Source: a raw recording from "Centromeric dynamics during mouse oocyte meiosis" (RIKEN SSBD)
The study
Confocal time-lapses of mouse oocytes in meiosis, concerned with SUMO, PIAS ligases, Sgo2 and PP2A at centromeres, and with centromeric cohesion.

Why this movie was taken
It is one of several recordings of oocytes expressing a dominant-negative PIAS tethered to kinetochores through a Rec8 fragment and CENP-C. By its name, the fragment here is cleavable (mNeonGreen-PIAS(dn)-Rec8f-CENP-C); companion movies use a fragment named as non-cleavable (nc), so the two sets can be compared. Left panel: fluorescence, maximum projection of 10 planes 2.6 µm apart; green is mNeonGreen on the fusion, magenta is H2B-mCherry (chromosomes). Right panel: transmitted light, middle plane only. 0.119 µm per pixel, field 30 µm. 161 frames, about 5.86 min apart, 0 to 937.1 min; the stage at the first frame is not recorded. No treatment time is given. Limits: depth is lost in the projection; images are smoothed, gamma 0.8, with one fixed contrast per channel for this movie, so a weak channel may show mostly background; bleaching is uncorrected; 2 frames are missing and black; jumps of the whole field are probably microscope re-centring. The movie was not chosen for what it shows and may be uneventful.

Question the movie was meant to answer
In an oocyte with the cleavable tether, how do the chromosomes and the green fusion signal behave over time, and does either change?

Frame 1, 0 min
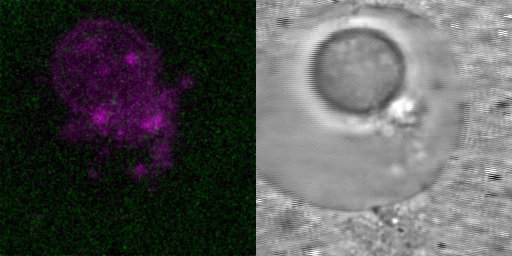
This is a fully grown mouse oocyte arrested in prophase of meiosis I, with its germinal vesicle (nucleus) still intact. In transmitted light the smooth nucleus, about 24 µm across, has a clear boundary and holds one large nucleolus of about 10 µm. H2B-mCherry shows chromatin that is still decondensed, draped over the nucleolus and trailing into the nucleoplasm. Its brighter clumps are probably chromocentres, where pericentromeric heterochromatin gathers. No individual bivalents can be made out.

When arrest is lifted, Cdk1 activity normally breaks down the nuclear envelope, bivalents condense, and a spindle aligns them over several hours. At anaphase I, separase cleaves Rec8 cohesin along the arms, while Sgo2-PP2A protects centromeric Rec8 so sister chromatids stay paired until meiosis II.

The experiment places dominant-negative PIAS, expected to interfere with SUMO ligation, at kinetochores through CENP-C. The Rec8 fragment presumably serves as a separase-cleavable link, so mNeonGreen should leave kinetochores if separase cuts it. That would make the fusion both a local perturbation and a cleavage sensor.

For now mNeonGreen forms no convincing centromeric foci above background. The fusion may not yet have accumulated, or may be too dilute to detect, so this frame cannot say whether it is tethered.

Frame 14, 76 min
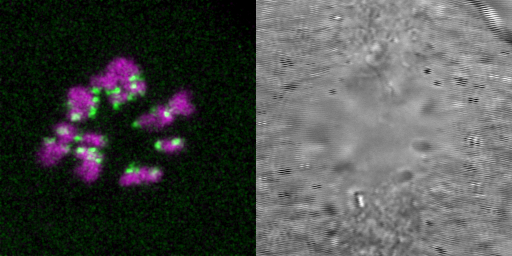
The oocyte resumes meiosis and enters prometaphase I. At 12 min the nucleolus is shrinking and chromatin is gathering into strands; by 23 min nucleolus and nuclear boundary are gone, so germinal vesicle breakdown falls between them. The oocyte was therefore probably already leaving arrest at 0 min.

mNeonGreen foci appear on chromatin in that same window and brighten by 35 min. The fusion probably waited, dilute, in the cytoplasm and bound centromeres through CENP-C once the envelope opened; a rise in fusion level or CENP-C binding could contribute.

H2B-mCherry shows chromatin condensing into one cluster by 35 min, resolving into bivalents by 53 min and spreading into a ring around an empty centre by 64–76 min, many foci facing inward. In other mouse oocytes, growing microtubules push chromosomes to the surface of the early spindle; that probably happens here, though microtubules are unlabelled. The persistent foci suggest the tether is largely intact, as expected before separase activation.

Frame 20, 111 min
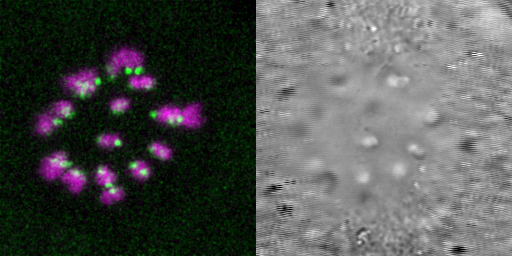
The oocyte remains in prometaphase I, and its bivalents are still separating from one another rather than aligning. H2B-mCherry shows the crowded group on one side loosening, so that by 105–111 min about 14 or 15 bodies can be told apart, some probably overlapping since a mouse oocyte has 20 bivalents. The set widens from roughly 18 × 15 to 20 × 19 µm. Several bivalents now sit within the former ring, so the chromosomes probably lie over the surface of a rounded, growing microtubule mass, seen in projection. The smooth, granule-poor zone around them fits a spindle region that excludes organelles, although microtubules are unlabelled.

mNeonGreen stays in discrete foci. Some small bivalents carry one at each end, as expected for homologous centromeres held apart by chiasmata, while foci on peripheral bivalents often face inward, probably toward microtubules. No homologues separate and no general loss of foci is evident, so there is no sign of separase cleavage.

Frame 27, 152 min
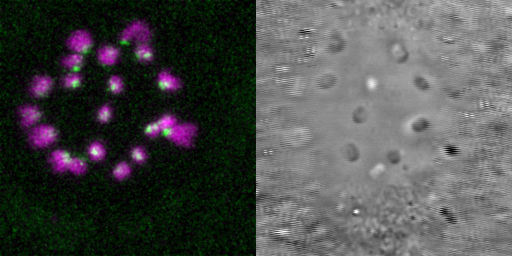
The oocyte stays in prometaphase I, and its bivalents finish individualizing without gathering on a plate. H2B-mCherry now resolves about 18–20 bodies, close to the 20 bivalents expected, because clustered groups on the ring have come apart; one side remains clumped. The set widens only slightly, to about 21 × 19 µm, so the gain comes mainly from separation within the ring.

Most bivalents lie around the periphery and only a few inside, with small shifts between frames. They probably ride on the outside of the microtubule mass. In other mouse oocytes chromosomes next form a belt around the elongating spindle; this ring could be such a belt seen nearly end-on, but the projection cannot separate that from a shell.

One peripheral bivalent opens into a loop at 146 min, as chiasmata on both arms could produce. mNeonGreen foci persist, often facing inward. Some look fainter at 152 min, but without scattered loss or homologue separation this does not indicate cleavage.

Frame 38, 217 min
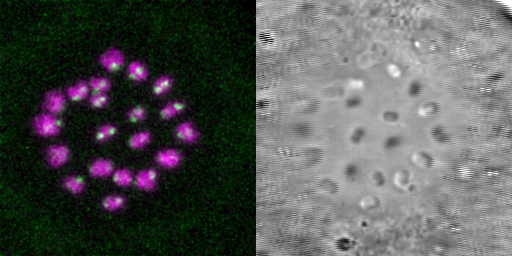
The oocyte remains in prometaphase I. Its last crowded bivalents come apart, and the ring evens out. H2B-mCherry now resolves 20 bodies, the full set of bivalents, after the clump on one flank separates by about 187 min. One bivalent lies outside the ring at 176–193 min with its foci facing inward, and rejoins by 205 min. Probably kinetochore–microtubule contacts draw it back. The set becomes rounder, about 19 × 19 µm, and does not expand further.

At 217 min transmitted light shows many ring and inner bivalents near its single plane. This favours a shallow belt seen roughly end-on over a deep shell, though focus depth is uncertain. Yet several bivalents show paired mNeonGreen foci separated within the image plane, which would not fit full biorientation on an end-on spindle. Attachments are probably still being sorted out.

Beneath the flicker caused by turning bivalents, mNeonGreen foci have begun to fade: their average contrast is about a sixth below its early level at 53–120 min. Most bivalents keep them and no homologues separate, so this slow loss precedes any sign of separase activity; bleaching or turnover of the fusion at CENP-C sites could cause it.

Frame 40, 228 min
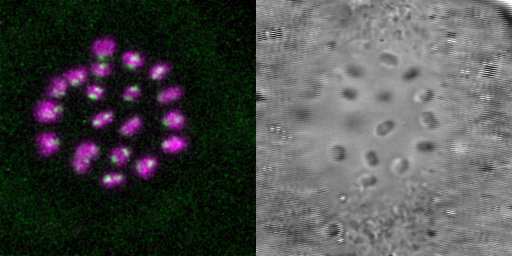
The oocyte remains in prometaphase I, still adjusting the positions of its bivalents. H2B-mCherry shows one peripheral bivalent moving inward until it overlaps its neighbour at 228 min, while on the opposite flank an inner bivalent pulls clear of the ring. All 20 can still be accounted for if the merged body is two bivalents. The set narrows slightly, from about 19 to 18 µm across, probably through kinetochore–microtubule pulling, but some tilting of the belt could look the same.

Several inner and flanking bivalents share a similar oblique orientation, most clearly at 223 min, with paired mNeonGreen foci at opposite ends in some. This might mean that homologous centromeres are being pulled along a common, tilted spindle axis; others point differently, so biorientation looks partial at best.

mNeonGreen foci fade on some bivalents and sharpen on others, consistent with turning and noise. Homologues stay paired, giving no sign of separase cleavage.

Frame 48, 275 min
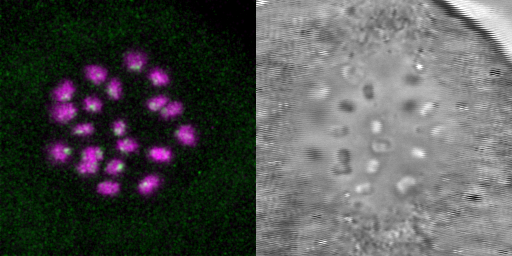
The oocyte remains in prometaphase I, with its bivalents repeatedly reorienting instead of holding one alignment. Around 246–252 min several inner and flanking bivalents lie along a common oblique axis, some drawn out with mNeonGreen foci at opposite ends, as if homologous kinetochores were pulled toward opposite poles. By 258–275 min many are shorter and point in different directions. The partial biorientation suggested at 228 min was therefore not stable; attachments are probably still being corrected, although tilting of the spindle could also foreshorten bivalents.

Inner bivalents spread apart and the ring loosens on one flank, yet H2B-mCherry still accounts for about 20 bivalents across some 17–18 µm. The oocyte surface comes a few micrometres closer to the chromosomes, which could be early spindle movement toward the cortex or a change in cell position or shape.

mNeonGreen foci vary from frame to frame, but their average contrast also keeps falling, to about two thirds of its early level. Most bivalents still carry foci and homologues stay paired, so a gradual loss or bleaching of the fusion is under way without evidence of cleavage.

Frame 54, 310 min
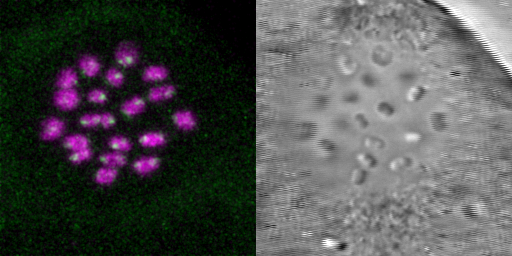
The oocyte remains in prometaphase I, and its bivalents come under shared tension again. After pointing in mixed directions at 275–281 min, many inner and flanking bivalents lengthen by 293–299 min along a common, slightly oblique axis, several with mNeonGreen foci at or just beyond opposite ends, as if microtubules pull homologous centromeres apart while chiasmata hold. They look shorter by 310 min, but part of the shared orientation remains, so biorientation is probably spreading but still unstable.

H2B-mCherry still accounts for 20 bivalents, spread over about 18 × 16 µm, and many of them lie in the single plane of transmitted light. A shallow belt seen roughly face-on and tilted would look like this: the tilt gives bivalents a common direction within the image, while congression along the spindle axis would be hidden by the projection. One flanking bivalent moves outward by 299 min and partly returns by 310 min, which fits continuing attachment correction.

mNeonGreen foci sharpen at 299 min and look softer later, on top of a continuing slow decline to about 60% of their early contrast. With homologues still paired, nothing indicates separase cleavage.

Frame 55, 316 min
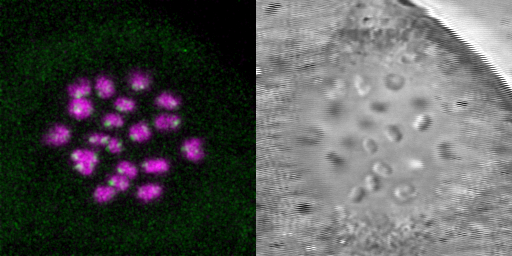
The oocyte remains in prometaphase I, and its bivalents keep turning individually. The shared oblique orientation seen at 310 min loosens: several flanking bivalents now tilt the other way, and one small inner bivalent swings out of line with its neighbour while keeping an mNeonGreen focus at each end. This probably reflects kinetochore–microtubule contacts still being released and remade, although a slight roll of the spindle could contribute.

Two flanking bivalents close into one overlapping body, so H2B-mCherry still accounts for 20. The group shortens by about 1 µm across that axis but stays roughly 18–19 µm along it; how far bivalents have congressed cannot be read from a projection that looks partly along the spindle. Chromosomes, organelle-poor zone and oocyte surface shift together by about 2–3 µm, so this is mostly movement of the whole oocyte or field, not spindle migration.

mNeonGreen foci persist, some paired at opposite ends, and homologues stay joined. Separase cleavage is still not evident.

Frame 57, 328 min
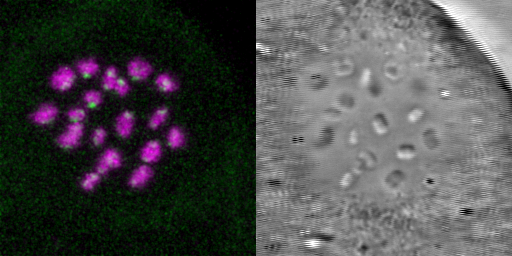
The oocyte remains in prometaphase I, and its bivalents turn toward a new shared direction. At 316 min several in the half of the group nearer the oocyte surface and in the tail lay roughly at 45° to that surface. By 322–328 min many have swung to point more directly toward it, and one or two carry mNeonGreen at opposite ends. Kinetochore–microtubule pulling is probably realigning homologues, but a spindle roll could turn many bivalents together. Others, especially along the opposite edge, keep mixed orientations, so biorientation still looks partial and unsettled.

H2B-mCherry can still account for 20 bivalents if the largest flanking body is two overlapping ones. The set stays about 18 × 16 µm. Chromosomes and organelle-poor zone shift together by about 2–3 µm, mostly parallel to the surface, so migration toward the cortex is not shown.

Some mNeonGreen foci sharpen at inward-facing ends while others fade, as expected when bivalents turn through the stack. Homologues remain joined, so separase cleavage is still not evident.

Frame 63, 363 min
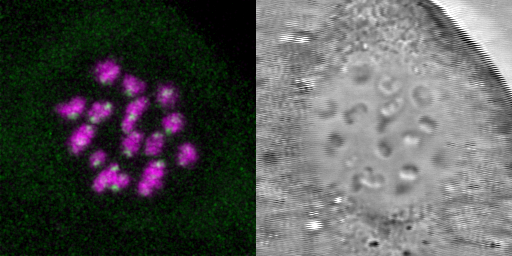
The oocyte remains in prometaphase I, but its bivalents now move together as well as individually. The whole set turns by roughly 15° in the image plane, mostly by 346 min, while the oocyte surface hardly turns. By 334–351 min many bivalents are lengthened along a shared axis that swings about 20° in the same sense, and one flanking bivalent shows mNeonGreen at opposite ends at 351 min. This fits rotation of the spindle as a unit, carrying bivalents partly under tension, though microtubules are unlabelled. By 363 min orientations are mixed again, so that attachment state is still not stable.

A pair of bivalents near the edge moves inward and several neighbours overlap, leaving about 14 outlines, probably through crowding in projection rather than chromosome loss. The set becomes slightly more compact, about 17 × 16 µm, roughly 5.7 h after germinal vesicle breakdown. Other mouse oocytes are scored as metaphase I at about 5.5 h [PMC7253481]; whether these bivalents are level along the spindle axis is hidden by the projection.

mNeonGreen foci persist on the bivalents at about half their early contrast, after a steady decline rather than a sudden drop. Homologues stay joined, so this loss is not evidence of separase cleavage.

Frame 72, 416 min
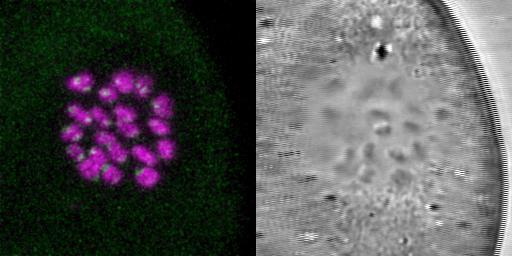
The oocyte reaches a more compact, more uniformly ordered arrangement, probably late prometaphase to metaphase I. H2B-mCherry resolves about 20 bivalents, and the set shrinks from about 17 × 16 to 14 × 14 µm, mostly by 410 min. Across 375–410 min most bivalents share one orientation, some with mNeonGreen at opposite ends, so microtubules probably now pull most homologues toward opposite poles.

That shared axis swings by roughly 75°, mostly after 398 min, while the set as a whole turns only about 15° and the direction of the nearest oocyte surface shows no matching change. A plate viewed nearly along the spindle axis would behave this way, since slight tilting would strongly change the projected direction. Many bivalents share the transmitted-light plane at 375–381 min, which supports this, so the spindle probably rocks while its chromosomes stay aligned.

mNeonGreen foci now average less than half of their early contrast, but pairs are still clear at 410 min and there is no step down at 416 min. A slow decline while homologues remain joined is what bleaching or turnover at CENP-C sites would give; separase cleavage would be expected at anaphase onset instead. Companion oocytes with the non-cleavable link fade similarly before anaphase.

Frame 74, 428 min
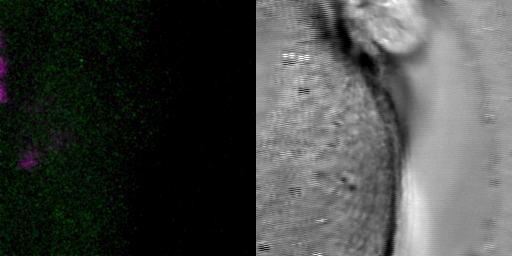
The oocyte probably enters anaphase I between 416 and 422 min, about 6.7 h after germinal vesicle breakdown. H2B-mCherry changes from about 20 rounded bivalents to roughly 30 smaller, mostly dimmer bodies, many crowded or overlapping, within a similar 13 × 15 µm outline. This is expected if homologues separate along a spindle seen nearly end-on, so that both sets overlap in projection. The chromosomes also change contrast in transmitted light, which fits movement out of its plane, although a focus shift could do the same. Separase probably cleaves arm Rec8 to release the chiasmata, but two separated sets are not resolved.

mNeonGreen foci persist on many bodies at 422 min, some weak, so loss of the tether is not complete then.

By 428 min chromosomes and oocyte surface have shifted together by about 13 µm, so this is displacement of the oocyte or field, not chromosome loss. Most chromosomes are out of view, leaving late cleavage untestable. The granular body outside the surface cannot be identified as a polar body.

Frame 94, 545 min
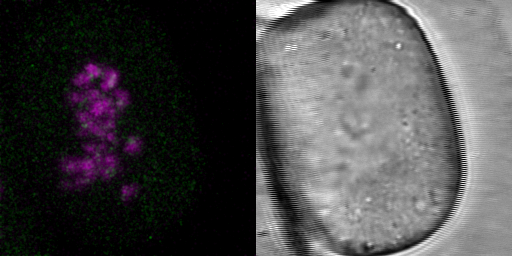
Meiosis I has probably completed while the chromosomes were out of view at 433–445 min, and the set now followed may be in the first polar body. By 527–545 min almost the whole outline of its cell fits in the field, only about 24 × 30 µm. That is far smaller than an oocyte whose nucleus alone measured 24 µm, although an oblique cut through the oocyte's edge cannot be excluded.

H2B-mCherry shows the set entering view at 451 min as a thin, curved plate of about 13 × 4.5 µm, as chromosomes gathered in late anaphase or telophase would appear. It looks broader from 469 min and ring-like at 480–521 min, consistent with a turning plate or a loosening set, then breaks up by 545 min into separate bodies over about 16 µm, two lying apart. Spindle support is probably failing. Chromatids and dyads cannot be told apart here.

mNeonGreen foci at 451–492 min have about the same contrast as just before anaphase onset, so centromeres show no abrupt net loss of fusion across the presumed anaphase I: cleavage was incomplete, or fresh protein bound afterwards. Foci fall to about a third of that level by 510 min, with partial recoveries, and are sparse and weak by 545 min, too late for the brief separase activity of anaphase; turning through the stack, dissociation, degradation or bleaching are likelier.

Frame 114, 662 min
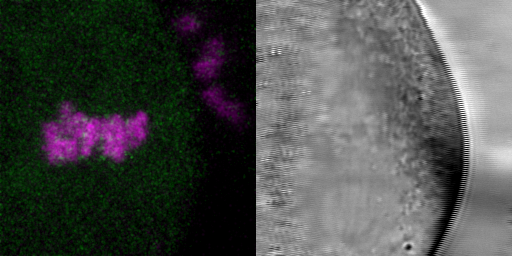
Meiosis I has completed: the small cell is the first polar body, now seen pressed against the oocyte, which carries its own chromosomes. H2B-mCherry shows the oocyte's set at the edge of view from 556 min, as clusters by 586 min and whole by 662 min, when it forms a compact plate of about 12 × 6 µm. The plate lies roughly perpendicular to the nearby surface, so the unlabelled spindle probably runs parallel to the cortex, as in metaphase II arrest of other mouse oocytes [PMC8448345]. The plate may have formed out of view.

The polar body's chromosomes scatter over more than 20 µm by 562 min and never realign; by 621–662 min they become blurred, elongated masses, suggesting spindle failure and perhaps degeneration, although defocus could contribute.

mNeonGreen foci are still detectable on several polar-body chromosomes at 562–586 min but remain about as weak as at 545 min, then fade further, so that fading lasts. Foci on the oocyte plate have similar low contrast but stand against higher cytoplasmic mNeonGreen, which could reflect continued synthesis, released fusion or greater cell thickness; it does not prove cleavage.

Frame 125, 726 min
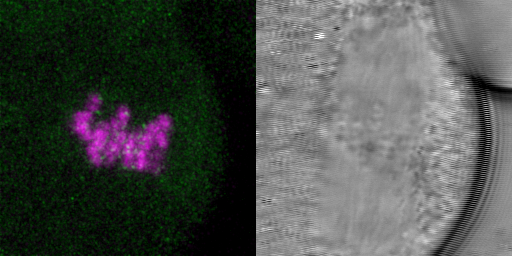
The oocyte holds its chromosomes at the equator of a meiosis II spindle without entering anaphase, as expected for metaphase II arrest. H2B-mCherry shows a plate that stays about 11–12 µm long while its thickness varies between roughly 7 and 9.5 µm. It is looser at 685 min, orderly at 715 min with rod-like chromosomes side by side, and ragged at 726 min with two projections on one face. Small kinetochore-driven movements probably cause this, although tilting could contribute.

At 726 min transmitted light shows a smooth, faintly striated zone about 10 µm wide, extending on both sides of the chromosomes and parallel to the surface. This supports the earlier spindle orientation, with organelles excluded from the microtubules.

Weak mNeonGreen foci recur on the plate, so some fusion probably occupies centromeres; retention and rebinding cannot be separated. The polar body's chromosomes leave view by 726 min, probably through relative movement or rotation, so their fate is unknown.

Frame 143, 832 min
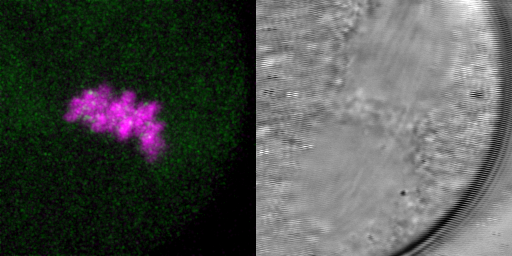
The oocyte remains in metaphase II arrest, with a bipolar spindle keeping most of its chromosomes in a plate for another 106 min. In transmitted light, smooth, finely striated zones lie on both sides of the chromosomes, and between about 750 and 773 min the striations tilt with the plate by roughly 20–25°. Microtubules are unlabelled, but this fits bundled fibres and a spindle turning as a unit, partly perhaps through oocyte rotation.

H2B-mCherry shows the plate still about 12 µm long. A small chromosome group at its cortical end projects toward one pole from 738 min and is separated from the plate by a clear gap at 750 min. It stays offset through 791 min, merges back around 797–808 min, and projects again at 820–832 min. At the plate's inner end another body stands apart toward the same pole at 773 and 785 min, and one projects toward the opposite pole at 756 and 785–791 min. Congression at both ends is therefore probably incomplete or attachments unstable. The rest stays aligned, which argues against wholesale loss of centromeric cohesion, although single chromatids cannot be ruled out.

Weak mNeonGreen foci recur at shifting places on the chromosomes. Some fusion therefore still appears centromeric, but whether it was never cleaved or bound later remains unresolved.

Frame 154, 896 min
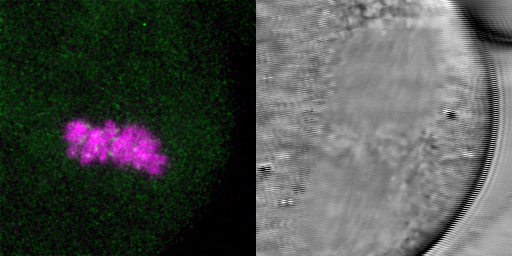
The oocyte remains in metaphase II arrest, and its misaligned chromosomes come partly back into line while the rest stay at the spindle equator. H2B-mCherry shows the small group at the plate's cortical end projecting toward one pole through 884 min, joined only by a narrow neck at 843–855 min. By 896 min it lies closer to the plate, making the whole set straighter. Microtubules probably draw it toward the equator as attachments are remade, although a tilt of the spindle could look similar and one frame does not prove lasting congression.

Gaps open between chromosome groups at 855–867 min and then narrow, so the plate stays flexible. No two sets separate. Smooth, faintly striated zones on both sides still indicate a bipolar spindle, and the plate's tilt increases and then decreases, probably as the spindle rocks.

Weak mNeonGreen foci recur within the chromosomes without a sustained trend, so retention and rebinding of the fusion still cannot be separated.

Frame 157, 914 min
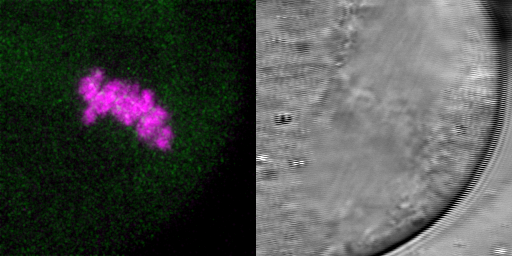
The oocyte remains in metaphase II arrest while its spindle turns as a unit. H2B-mCherry shows the plate's long axis steepening from roughly 13° at 896 min to about 36° at 908 min, then easing to about 29° by 914 min, and the faintly striated zones on both sides tilt with it by a similar amount. The oocyte surface shows no comparable turn, so the spindle probably rotates within the cytoplasm, although oocyte rolling could contribute. Plate and surface also shift together by about 4 µm, which is not spindle migration.

The realignment at 896 min did not last: the cortical-end group projects toward one pole again at 902–908 min on a narrow neck, then lies closer to the tilted plate. At the inner end, one arm points toward that same pole from 902 min and another toward the opposite pole by 914 min, probably reflecting unsettled attachments. No two sets separate.

Weak mNeonGreen foci recur without a trend, leaving retention versus rebinding unresolved.

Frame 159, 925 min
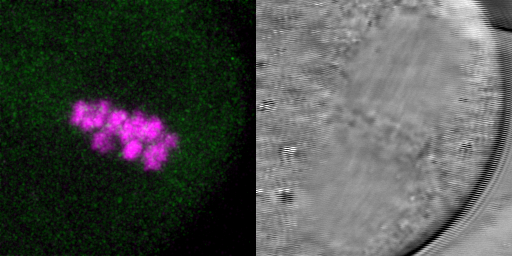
The oocyte remains in metaphase II arrest, and its spindle rocks slightly back while the plate loosens. H2B-mCherry shows the plate's tilt easing from about 29° at 914 min to roughly 23° by 925 min. The striated zones on both sides turn with it by a similar few degrees, while the oocyte surface turns little, so the spindle probably swings as a unit. The two arms at the plate's inner end are drawn in or turned out of view by 920 min, which fits attachments still being remade.

By 925 min individual chromosomes stand out more clearly: a main row remains, and three bodies bulge from the face toward one pole, one of them dimmer and barely attached. The set broadens to about 5–6 µm. A plate tipped in depth would look like this, as would a few chromosomes slipping off the equator. It is not anaphase II, because only one face is affected and no matching set moves to the other pole.

Weak mNeonGreen foci are clearer at 920 min and softer at 925 min, within their usual flicker, so retention versus rebinding stays open.

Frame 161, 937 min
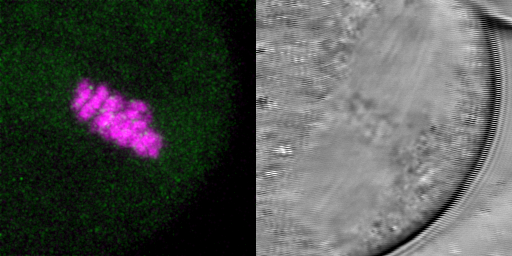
The oocyte remains in metaphase II arrest to the end of the movie, and its loosened plate becomes compact again. H2B-mCherry shows the three bodies that bulged at 925 min back against the main row by 931 min. By 937 min two rod-like chromosomes at the inner end lie side by side along the direction of the spindle striations. This probably reflects attachments that bring paired sisters back to the equator, although a plate tipping back in depth could look the same. Alignment is still imperfect, as a small group now projects from the opposite face. The plate tilts from roughly 23° to 35°, and the striated zones tilt slightly with it, so the spindle swings again.

Several weak mNeonGreen foci sharpen in and between chromosomes at 937 min, so some fusion probably occupies centromeres. The persistent plate shows no wholesale loss of sister cohesion and no anaphase II. Foci were clearer in meiosis I, but most of that weakening came before homologues separated, so it cannot be credited to separase; bleaching, turnover, later cleavage and rebinding remain unresolved.

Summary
The oocyte resumes meiosis, with its nuclear envelope breaking down between 12 and 23 min, and is arrested in metaphase II by the end. As chromatin condenses, mNeonGreen foci appear on it, probably because CENP-C recruits the fusion to centromeres. Twenty bivalents individualize by about 217 min. Their homologous centromeres are repeatedly drawn apart while chiasmata presumably hold them together, and orientations stay unsettled through 363 min, as expected while microtubule attachments are being corrected. By 410–416 min the set is compact, at late prometaphase or metaphase I, seen nearly along the spindle. Between 416 and 422 min about 20 bodies become roughly 30, so homologues probably separate as separase cuts arm Rec8. Displacement then hides late anaphase.

Chromosomes followed from 451 min lie in the first polar body, first as a thin plate; they scatter by 562 min. The oocyte's own set is fully in view at 662 min as a plate. It holds until 937 min, with small groups slipping out and returning and no anaphase II. Smooth, striated zones on both sides fit a bipolar spindle.

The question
The movie answers this partly. Both the chromosomes and the fusion signal change. Bivalents form, probably separate at 416–422 min, and the oocyte's chromosomes then stay in a metaphase II plate (662–937 min), without wholesale loss of sister cohesion. mNeonGreen is undetected on chromatin at 0 min and brightest at centromeres at about 50–120 min. Focus contrast then falls gradually by more than half before anaphase (416 min), and foci are weak but recurrent on the plate, at roughly a fifth of their early contrast (726 and 937 min).

The weakening does not report cleavage of the Rec8 link. Most of it happens while homologues are still joined, and polar-body foci at 451–492 min are about as strong as those at 416 min, so no step down marks anaphase. Two non-cleavable companions imaged the same day lose about half of their focus contrast before anaphase, and one of them keeps about a quarter in meiosis II. A second cleavable oocyte, from another day, also keeps about a quarter. Partial cleavage followed by rebinding remains possible, because late anaphase and the oocyte's own set before 556 min were missed.

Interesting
1. Centromeres lose fusion signal slowly through meiosis I, with either link (here about 76–416 min). Turnover at CENP-C sites or mNeonGreen bleaching could explain this; H2B-mCherry does not fade in parallel, though that is a different fluorophore. Confidence in the decline is high, and in its cause low. Test by imaging sister oocytes at very different frame rates, by photobleaching single centromeres, and with a centromere reference signal.

2. Small groups repeatedly leave the metaphase II plate (738–937 min), one clearly separated at 750 min. Residual dominant-negative PIAS might weaken centromeric cohesion or attachment correction. Confidence in the misalignment is moderate, since tilt contributes; confidence in the cause is low. Test with spreads separating dyads from single chromatids, cold-stable microtubule staining, and controls with wild-type PIAS or no fusion.

3. Chromosome sets turn as units, by about 15° at 328–363 min and by up to about 25° in metaphase II (896–937 min). This suggests a loosely anchored spindle pushed by cortical actin or cytoplasmic flow. Confidence is moderate, as oocyte rolling may contribute. Test with labelled microtubules, a cortical landmark and acute actin inhibition.

